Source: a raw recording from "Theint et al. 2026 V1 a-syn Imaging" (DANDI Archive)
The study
Lewy body dementias involve alpha-synuclein aggregates in cortical neurons and impaired visual perception. The authors inject primary visual cortex (V1) of Thy1-jRGECO1a mice with alpha-synuclein pre-formed fibrils, which seed aggregates, or a control solution, then image the awake animals through a cranial window over the following months.

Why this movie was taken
It is one of many recordings collected to measure spontaneous and visually evoked activity; this one is during gratings, 4 months after injection. Which injection the mouse received is not stated. jRGECO1a, a red calcium indicator, brightens in neurons and their processes when they fire; aggregates are not reported. Left: fluorescence in upper-layer V1. Right: the same field as rise above each pixel's 30th percentile, black 0% to white +60%; faint flickering grain is photon noise. By protocol, gratings in one of 8 directions drift for 1 s, with 3 s of gray between; onsets and directions are not recorded. The clip is 59.6 s of a longer recording: 150 frames, each averaging four raw 10 Hz frames (0.4 s), so brief events are blurred. Pixels 1.1 µm. Frames were rigidly aligned; motion in depth and bleaching remain. The picture may be rotated or mirrored.

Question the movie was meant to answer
Which cells or regions, if any, change in fluorescence during grating presentation, when, and how strongly?

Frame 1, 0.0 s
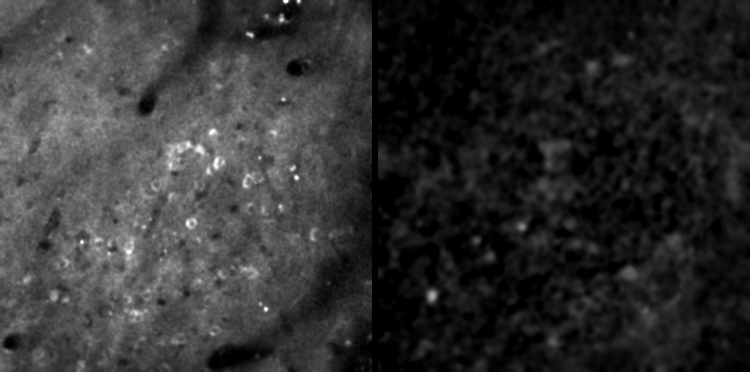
Pyramidal neurons of upper-layer V1 carry jRGECO1a here, and many show as rings because the indicator fills the cytoplasm and is largely kept out of the nucleus. The diffuse glow between them is neuropil, the pooled dendrites and axons of labelled cells, while blood vessels, whose plasma holds no indicator, cross it as dark trunks and round holes. A few compact, very bright spots are probably indicator packed into lysosomes, which jRGECO1a is known to do in other work, or autofluorescent material; nothing here identifies them as alpha-synuclein.

When a neuron fires, calcium enters through voltage-gated channels and jRGECO1a brightens within tens of milliseconds, then fades over several hundred. In mouse V1, a drifting grating typically recruits a sparse set of cells tuned to its direction, along with broader neuropil input. The gratings test whether such responses remain four months after injection, which may or may not have seeded aggregates.

The network is now mostly quiet. One small soma-sized spot stands well above its baseline, a few others rise weakly, and neuropil is nearly flat. These cells may be firing or decaying from earlier activity, spontaneous or evoked; one frame cannot say which.

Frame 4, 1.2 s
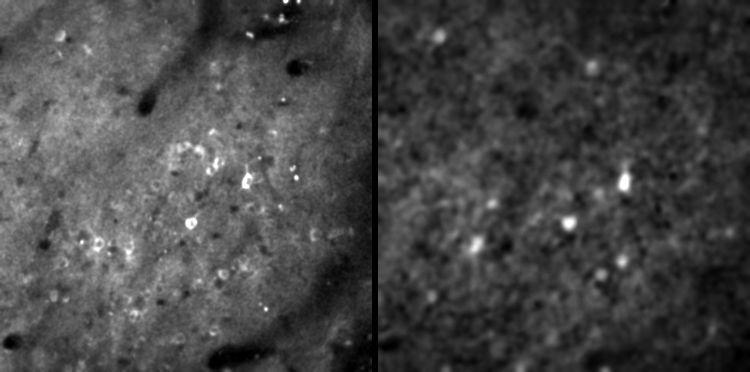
A sparse group of pyramidal neurons has started firing within about a second. The neuropil lifts across most of the field first, by about 7% at 0.4 s and further by 1.2 s, which fits a weak, widespread synaptic drive, although a small shift in depth could add to it. At 0.8 s two well-filled cells begin to brighten, one near the centre and one beside it. By 1.2 s both are near or above +60%, a third has joined them, and several others show smaller rises. Signal still climbing over two frames suggests bursts of spikes rather than single ones, with calcium adding up faster than the indicator releases it. In the brightest cell the signal runs into a short process, probably a proximal dendrite.

Neighbouring labelled cells stay near baseline, so the recruitment is selective, as expected for direction-tuned cells. A spontaneous event could look the same; recurrence at roughly 4 s spacing would favour the grating. The cell active at 0.0 s dips at 0.4 s but is back to its first level at 0.8 s, as the group begins to rise, so it cannot be cleanly separated from this group.

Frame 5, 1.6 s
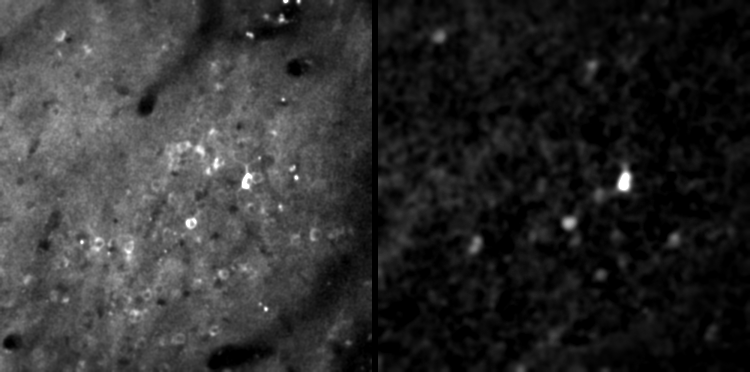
Most of the recruited neurons have stopped firing or slowed, and calcium is being pumped out and buffered while one cell keeps going. The brightest cell stays at or above the +60% ceiling, and its saturated area has grown slightly. That fits continued spiking, though the clipped scale hides its true peak. The cell near the centre falls below the ceiling and the third cell drops by roughly half, a pace consistent with jRGECO1a's decay over several hundred milliseconds. Two weaker responders are almost gone, which suggests only a few spikes each. One cell to the side of the group now stands out faintly.

The neuropil falls back by about a tenth across the whole field within one frame, as brief synaptic drive ending could produce. A depth shift should also have changed the compact bright spots, and they hold their brightness, so nothing here shows one. The rings may look sharper simply because the glow around them has dimmed. I still trust the cell-specific differences more than the neuropil.

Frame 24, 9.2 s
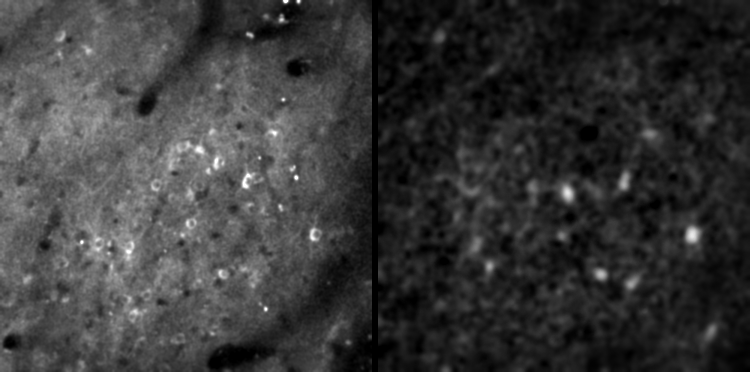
Activity in the local network passes between small, changing groups of pyramidal neurons. By 2.8 s the first group has almost entirely decayed. At 3.2 s a previously quiet neuron in the upper cluster bursts to the ceiling, and calcium fills its dendrites: one curves about 60 µm past the end of the vessel. Signal through so much of the arbor fits a strong burst, probably with spikes spreading back into the dendrites. The central neuron and the cell to the side that was active at 0.0 s rise with it. The dendrites are almost lost by 3.6 s, and at 4.0 s the field is nearly silent.

At 5.2 s the neuron that dominated at 1.6 s returns almost to the ceiling with several other cells, and rises again at 6.4 and 8.4 s. By 8.0 s a different neuron also reaches +60%, with faint processes radiating from its soma, probably dendrites. It dips and is strong again at 9.2 s, while others rise near the centre.

The returns at 5.2 and 8.4 s, each about 4 s after the last cycle's rise, favour the grating, and changing directions could explain the changing partners. The bursts at 3.2 and 6.4 s fit that rhythm less well, so spontaneous firing remains likely too. At 2.8 s several rings change as neuropil dims, so a depth shift could contribute there.

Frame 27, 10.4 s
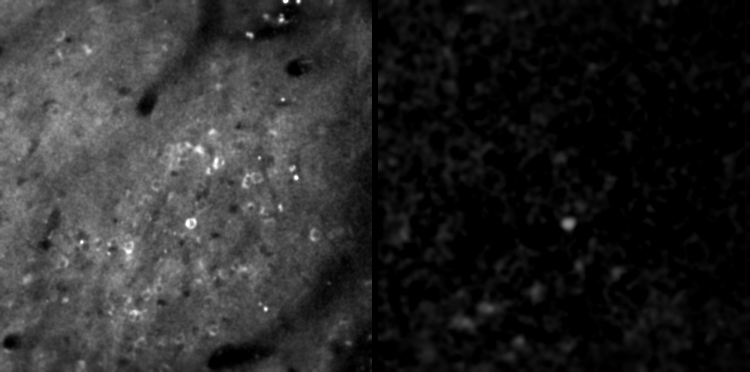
The group of pyramidal neurons active at 9.2 s falls nearly silent, and one neuron near the centre takes over. Most of the group loses more than half its signal within 0.4 s, by 9.6 s, and the neuropil drops by about 7% with it. The cell off to the side fades over about three frames instead, roughly halving at each step, as expected of indicator decay after a burst. The faster cells also fall at a pace jRGECO1a can follow, so the end of firing is enough to explain the shared drop; the steady compact spots give no sign of a depth shift.

The central neuron is near baseline at 9.2 and 9.6 s. It then brightens by 10.0 s and holds at 10.4 s while its neighbours stay quiet. Its sustained, sharp ring fits continued spiking. A cell at the lower vessel, raised since 8.0 s, fades by 10.0 s.

Group activity near 1.2, 5.2 and 9.2 s is compatible with the 4 s grating cycle; this lone later response looks more spontaneous, but neither can be confirmed without onsets.

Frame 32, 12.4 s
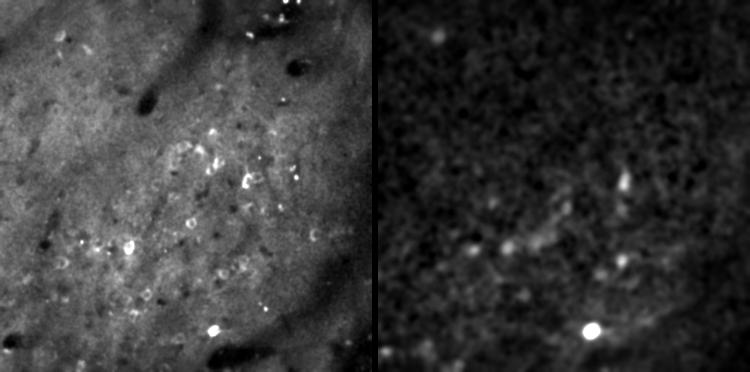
The local network moves from one persistently active pyramidal neuron to a larger, staggered set of cells. The central neuron stays raised until 12.0 s, then is near baseline by 12.4 s. Two seconds outlasts jRGECO1a's usual decay, so it probably kept spiking; its dip at 10.8 s may be a pause.

Others join one by one: a cell at the lower border at 11.2 s, which reaches the ceiling at 11.6 s, another below the centre at 11.6 s, and at 12.0 s the neuron that dominated at 1.6 s. At 12.4 s, a neuron beside the lower vessel jumps from a faint rise to above +60%, consistent with a strong burst. The cell below the centre fades as its close neighbour brightens, so firing is not shared by proximity.

The 1.6 s neuron has now risen near 0.8, 5.2, 8.4 and 12.0 s, once in each 4 s cycle, which favours drive by the gratings. A strictly direction-tuned cell would skip most cycles, so it would have to be broadly responsive. Neuropil nearly vanishes at 11.2 s and lifts at 12.4 s, but cells recruited earlier make a purely grating-locked group response unlikely.

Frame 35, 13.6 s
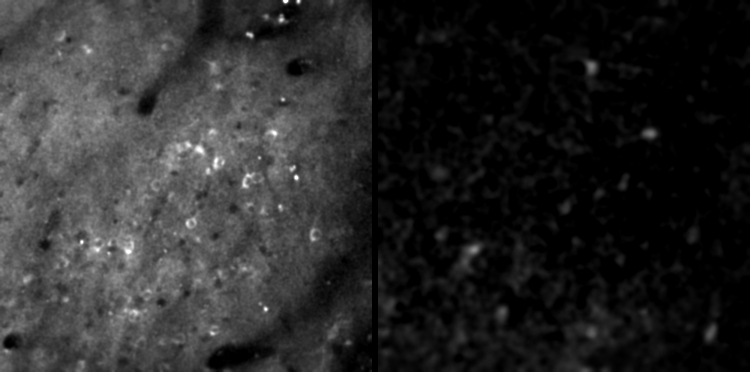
The recruited group stops firing in stages, then the whole local network falls nearly silent. The strongly bursting neuron beside the lower vessel stays above +60% at 12.8 s, drops to about +40% by 13.2 s and about +20% at 13.6 s. That halving per frame fits a burst ending and jRGECO1a releasing its calcium.

Meanwhile activity passes to other neurons. One at the lower border, faintly raised at 12.4 s, approaches the ceiling at 12.8 s. At 13.2 s two cells next to the persistently active upper neuron, the one that dominated at 1.6 s, brighten, along with a stronger one beyond them. Their late start suggests separate drive or later recruitment rather than one synchronous response.

By 13.6 s most of these signals and the neuropil have dropped together within one frame. Reduced synaptic drive could explain this; some lower rings blur while a cell near the upper vessel appears, so a small depth shift may add to the silence, though the compact bright spots hold steady. Roughly one second of group activity from 12.4 s is compatible with a grating, but staggered spontaneous firing would look similar.

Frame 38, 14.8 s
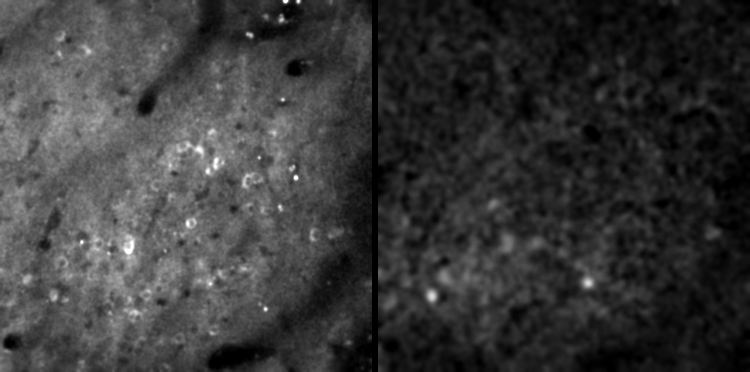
The local network resumes sparse firing after the lull, and within a second it passes from one small set of pyramidal neurons to another. At 14.0 s a cell at the edge of the labelled field and one in the upper cluster brighten moderately. The edge cell strengthens slightly by 14.4 s as the upper one fades, and both are nearly lost by 14.8 s. Two other neurons then dominate: one next to the former edge cell jumps from baseline, while the other, farther toward the lower vessel, was faintly raised at 14.4 s. The first is the cell that was active at 0.0 and 3.2 s. Single-frame jumps fit short bursts, and the edge cell's halving in 0.4 s is what jRGECO1a decay alone would give.

Neuropil rises, falls and rises again in successive frames while some rings vanish and others appear, so depth motion may contribute. The final lift is strongest around the lower active cells, leaving room for local synaptic drive. If gratings follow the tentative 4 s phase (next near 16.4 s), this activity falls in the gray period and is probably spontaneous.

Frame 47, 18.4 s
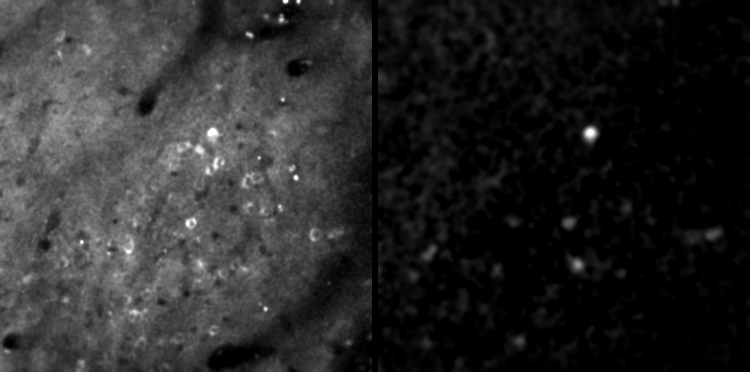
Pyramidal neurons keep firing in a relay of strong, mostly single-cell bursts rather than as a group. The edge-side cell active at 14.8 s strengthens at 15.2 s and is gone by 16.0 s, while its partner toward the lower vessel fades sooner. Several cells rise weakly at 16.0 s. One of them, below the centre, bursts by 16.8 s, roughly halves by 17.2 s and is lost by 17.6 s, a plausible course for indicator decay. An upper-cluster neuron then takes over, rising at 17.6 s and staying near the +60% ceiling at 18.0 and 18.4 s as its soma fills with signal. Because the surrounding neuropil has gone dark, this rise is probably real spiking.

The 16.8 s burst fits the tentative grating phase, but the upper-cluster burst comes late for it, suggesting spontaneous firing or an offset response.

Neuropil and one thin process, probably a dendrite, lift at 17.6 s. The central neuron's ring stays dim from 16.8 to 17.6 s and then returns. A cell that fires often sinks to its own low level whenever it pauses, so this need not be a depth shift, although a small one could add to both changes.

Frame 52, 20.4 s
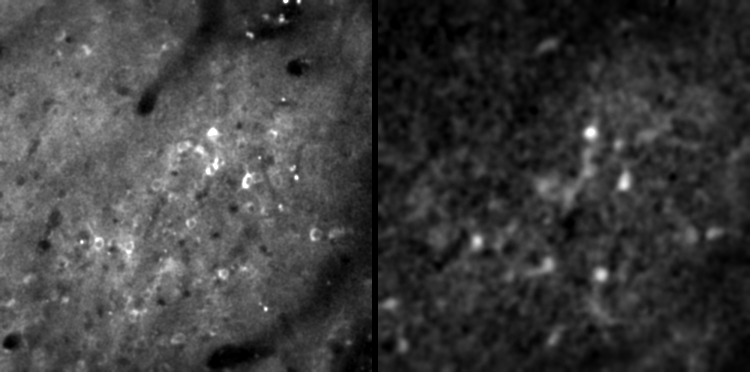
Several pyramidal neurons stay active at once, while others add brief bursts. The upper-cluster neuron fires in repeated bouts, weak at 18.8 s, strong at 19.2 s, almost lost at 19.6 s and back at the ceiling by 20.4 s, and a cell toward the lower vessel persists from 18.8 s, probably through repeated spiking. The whole field dims at 19.6 s, with neuropil falling by about 10%. The upper neuron's fall is several times larger than that, so it probably paused, and the steady compact spots give no sign of motion.

Two upper-cluster neighbours rise at 19.2 s and are nearly lost by 19.6 s. At 20.0 s the edge-side neuron that peaked at 8.0 s jumps past +60%, and the neuron that dominated at 1.6 s brightens. The edge cell drops by more than half by 20.4 s even as the neuropil rises, so its fall fits a short burst ending, while the other keeps going.

By 20.4 s one of a bright pair well away from the cluster joins, and a faint band, perhaps dendrites, extends below the upper neuron. The broad neuropil lift matches the tentative 4 s grating phase, and the 1.6 s neuron has again risen on that cycle; depth motion could add to the lift, but a shared synaptic drive is the simpler reading.

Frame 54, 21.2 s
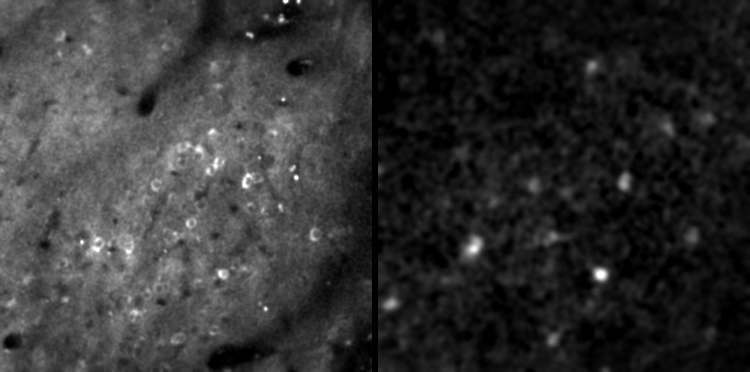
The upper-cluster neuron's roughly three-second active period ends, and firing shifts to fewer, separate pyramidal neurons. That cell falls from the ceiling to about +25% by 20.8 s and is lost by 21.2 s, the pace expected when spiking stops and jRGECO1a releases its calcium. The band below it breaks into separate spots and then fades; one spot brightens at 20.8 s, so part of the band may have been small somata or several processes rather than one dendrite.

Two neurons dip at 20.8 s and then strengthen by 21.2 s as neuropil keeps falling: the one toward the lower vessel, and one of a bright pair well away from the cluster, which also fired at 1.2 s. Renewed bursts fit, although sharper rings in that pair leave room for some refocusing. The neuron that dominated at 1.6 s fades slowly.

Neuropil is already falling by 20.8 s but is still above its usual level at 21.2 s, so the lift jumps within one frame and decays over about a second. That shape is compatible with a brief grating response or a passing spontaneous input.

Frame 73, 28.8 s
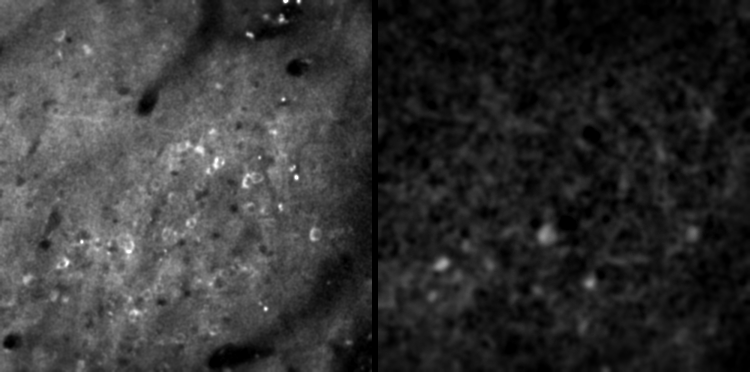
The network goes from scattered single-cell firing to a group response, then back to sparse activity. The cell toward the lower vessel is lost by 22.0 s, when the upper-cluster neuron and a neighbour briefly rise again. By 23.6 s the edge-side cell seen at 15.2 s is again at +60%, and the neuron that peaked at 20.0 s, at the opposite edge of the labelled field, begins to rise. By 24.8 s the first is back near baseline, consistent with a burst that ended. The other has strengthened and several upper-cluster cells have joined it over raised neuropil, among them the neuron that dominated at 1.6 s, which peaks at 25.2 s. This group fits the tentative 4 s grating phase, as the larger one at 20.4 s did, although the edge neuron's earlier start suggests some independent firing.

At 27.6 s neuropil falls about 13% below its usual level while a few somata stay raised. The rings and compact spots do not change with it, so shared quieting of the neuropil is likelier than depth motion. At 28.4–28.8 s neuropil and thin processes return, near the next expected grating, as other cells appear and the upper and central neurons stay dim; depth motion may add to this, but the timing suits renewed synaptic drive.

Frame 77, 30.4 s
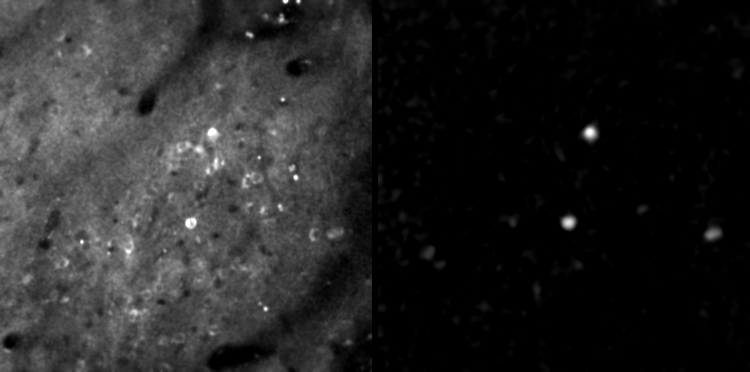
Two pyramidal neurons burst strongly, one after the other, while the surrounding network quiets. The upper-cluster neuron passes +60% at 29.6 s, with faint thin processes around it that may be its dendrites. The central neuron follows at 30.0 s, and both are still strongly raised at 30.4 s. Their different onsets and filled somata fit real bursts, with high calcium probably persisting or being renewed by further spikes; each had been quiet at 28.8 s.

Near the field's edge, one ring strengthens at 29.2 s and fades as its neighbour appears at 29.6 s, a swap that could be depth motion, although the neighbour also fired at 5.6 s, six cycles of 4 s earlier. Two cells on the opposite side brighten together at 30.0 s, then fade.

Neuropil and the thin processes drop across the field by 30.4 s. The drop is uniform, but the rings and compact spots show no clear shift with it, so quieting of shared input is a fair reading. The bursts begin about a second after the tentative grating onset (28.4–28.8 s), so late, offset and spontaneous firing all remain possible.

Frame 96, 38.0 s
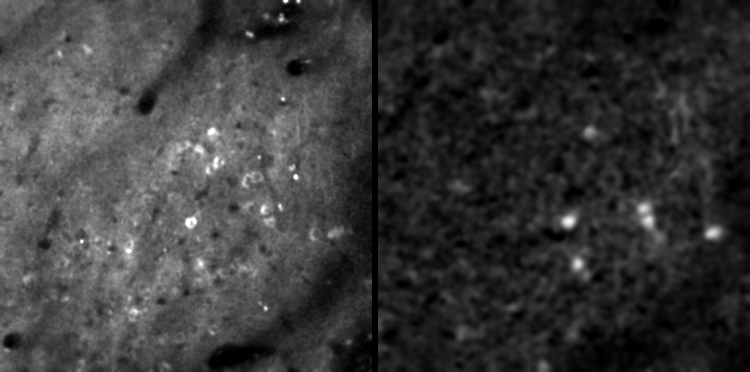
The network falls nearly silent, then returns to group firing by 38.0 s. The upper-cluster and central neurons have largely lost their calcium signal by 31.6 s, consistent with their bursts ending. At 32.0 s the upper neuron, the lower-vessel neuron and a cell between them rise for one frame as neuropil lifts, a little before the tentative 4 s phase predicts; by 32.8 s little stays raised. At 34.4 s a crescent lights up beside the vessel's end, exactly where the dendrite of the 3.2 s neuron ran. It is probably that dendrite, brightened by calcium or brought into focus without its soma.

The central neuron is faintly raised at 34.0 and 35.6 s, falls to baseline at 36.4 s, and then bursts, reaching +60% at 37.2 s and holding to 38.0 s, which favours repeated spiking. A cell below it rises with it. At 37.6 s the edge cell and one of a neighbouring pair jump, the second of the pair follows by 38.0 s, and the upper-cluster neuron rises moderately. Three of these were also active at 30.4 s, which fits shared drive on a repeated cycle.

Thin parallel processes, probably dendrites or axons, also appear, and the pair's rings sharpen. Refocusing may therefore add to the group and neuropil rise.

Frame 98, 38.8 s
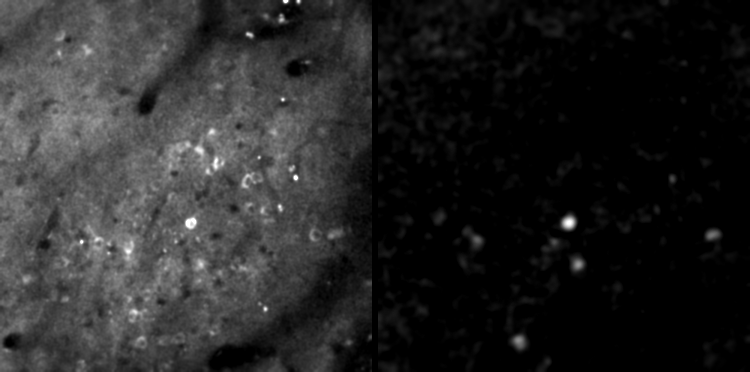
The group response breaks up, leaving the central pyramidal neuron as the most active cell. It stays strongly raised while the neuropil around it goes dark, so it is probably still spiking; refocusing alone would not easily explain this.

The other members leave at different times. The bright pair is much weaker by 38.4 s and lost by 38.8 s, with the upper-cluster neuron fading alongside. The cell below the centre instead peaks at 38.4 s, when signal extends into short processes, probably proximal dendrites, then falls by roughly half, consistent with a burst ending. The edge cell holds through 38.4 s before dimming. A lower-border neuron begins at 38.4 s and strengthens, so recruitment continues as others stop.

At 38.4 s a thin process, possibly a dendrite, runs toward the edge cell where separate parallel strands had appeared, and all are gone by 38.8 s. The neuropil falls by about a tenth over the same two frames while the compact bright spots stay steady, so the loss looks more like calcium clearing from shared processes than a depth shift, although dimming rings in the pair leave some doubt. The staggered somatic changes do not identify a grating onset.

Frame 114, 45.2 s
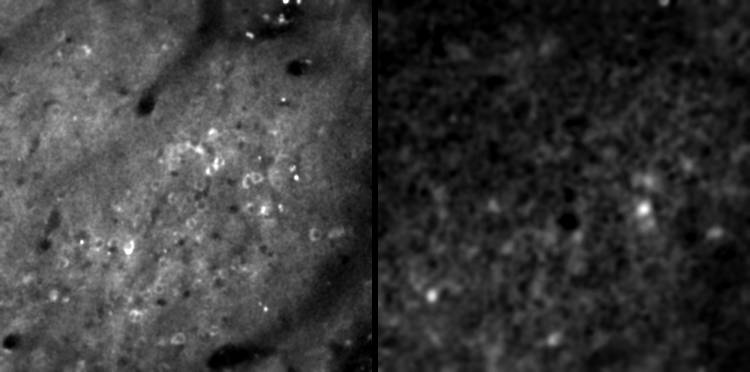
The upper-cluster pyramidal neuron takes over from the central one, then activity spreads to a different, scattered set of cells. The central neuron has lost its signal by 40.0 s, while the upper neuron is already past +60%. It stays near or above there, with its soma filled, from 39.6 to 42.0 s whether the neuropil is dark or raised, so sustained spiking explains it better than refocusing. By 43.2 s it is at baseline, enough time for firing to stop and jRGECO1a to release its calcium. The edge cell is active at 40.0, 42.0 and 43.2 s but weak at 40.8 s, probably through repeated bursts. Cells near the lower border fire at 42.0–42.4 s and one below the centre at 42.8 s.

At 44.0 s about ten somata rise moderately over dark neuropil, and by 44.4 s nearly everything is quiet, with neuropil about 14% below its usual level. Neuropil rebounds within one frame at 44.8 s, and by 45.2 s one member of the pair that fired at 38.0 s dominates. The central neuron's ring stays sharp and in place but is dim, so it is probably just silent rather than out of focus. The rebound lands on the tentative 44.8 s phase, which favours shared synaptic drive, but one cycle cannot confirm a grating response.

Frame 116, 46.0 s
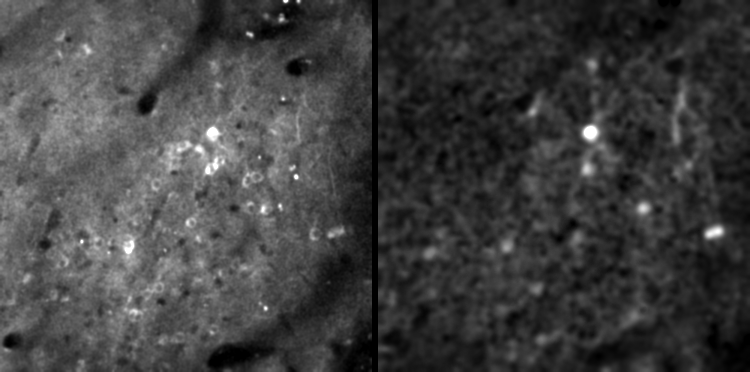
A small group of pyramidal neurons bursts, and the upper-cluster neuron becomes the strongest. It jumps from near baseline to the ceiling at 45.6 s and by 46.0 s its filled soma is above +60%, so spiking probably continued across both frames. The edge cell also passes the ceiling at 45.6 s and holds. The pair member that led at 45.2 s peaks then and is already fading, consistent with a burst ending, while a cell below the centre flares for about one frame. A close neighbour of the upper neuron joins at 46.0 s.

A branched process, probably a dendrite, appears at 46.0 s with no clear parent soma, in the place where thin strands appeared at 17.6, 29.6 and 38.0 s. The streak beside the vessel's end returns too, along the dendrite of the neuron that burst at 3.2 s; its soma is not clearly active, so calcium or a small depth change could explain it.

The upper neuron's rises at 17.6, 29.6 and 45.6 s are separated by multiples of 4 s, and so are the edge cell's at 5.6, 29.6, 37.6, 41.6 and 45.6 s. That favours a grating response on selected cycles, as expected of tuned cells, though the upper neuron's long activity around 40–42 s does not fit.

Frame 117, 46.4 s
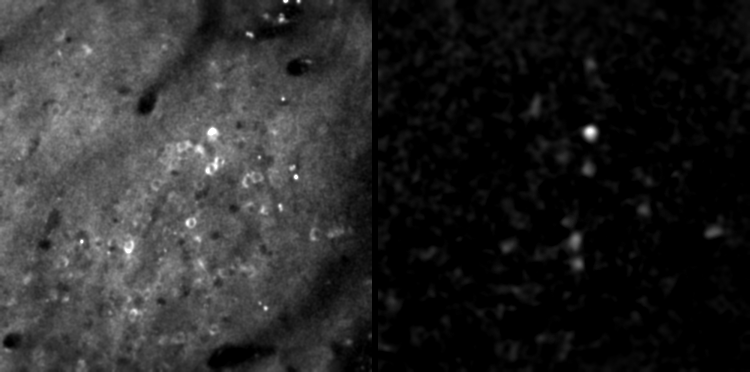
Most of the burst group is losing its calcium signal, while the upper-cluster neuron stays strongly raised. That cell remains near +60%, with only a smaller saturated area, as the surrounding neuropil goes dark. Continued spiking is the likeliest reason, though slow decay from a clipped peak is possible. The edge cell falls from the ceiling to a modest rise, and the pair member that led at 45.2 s drops by more than half. The upper neuron's neighbour also fades, so its joining was brief.

Two cells below the centre stand out moderately against this trend, which could be new firing, or simply rings that show better now the glow around them has dimmed.

The neuropil falls by about 11% within 0.4 s and the branched process vanishes with it. The compact bright spots hold their brightness, so this looks more like calcium clearing from shared processes as input stops than a depth shift. It follows about two seconds of raised neuropil that began at 44.8 s, a course that would suit a one-second grating plus indicator decay.

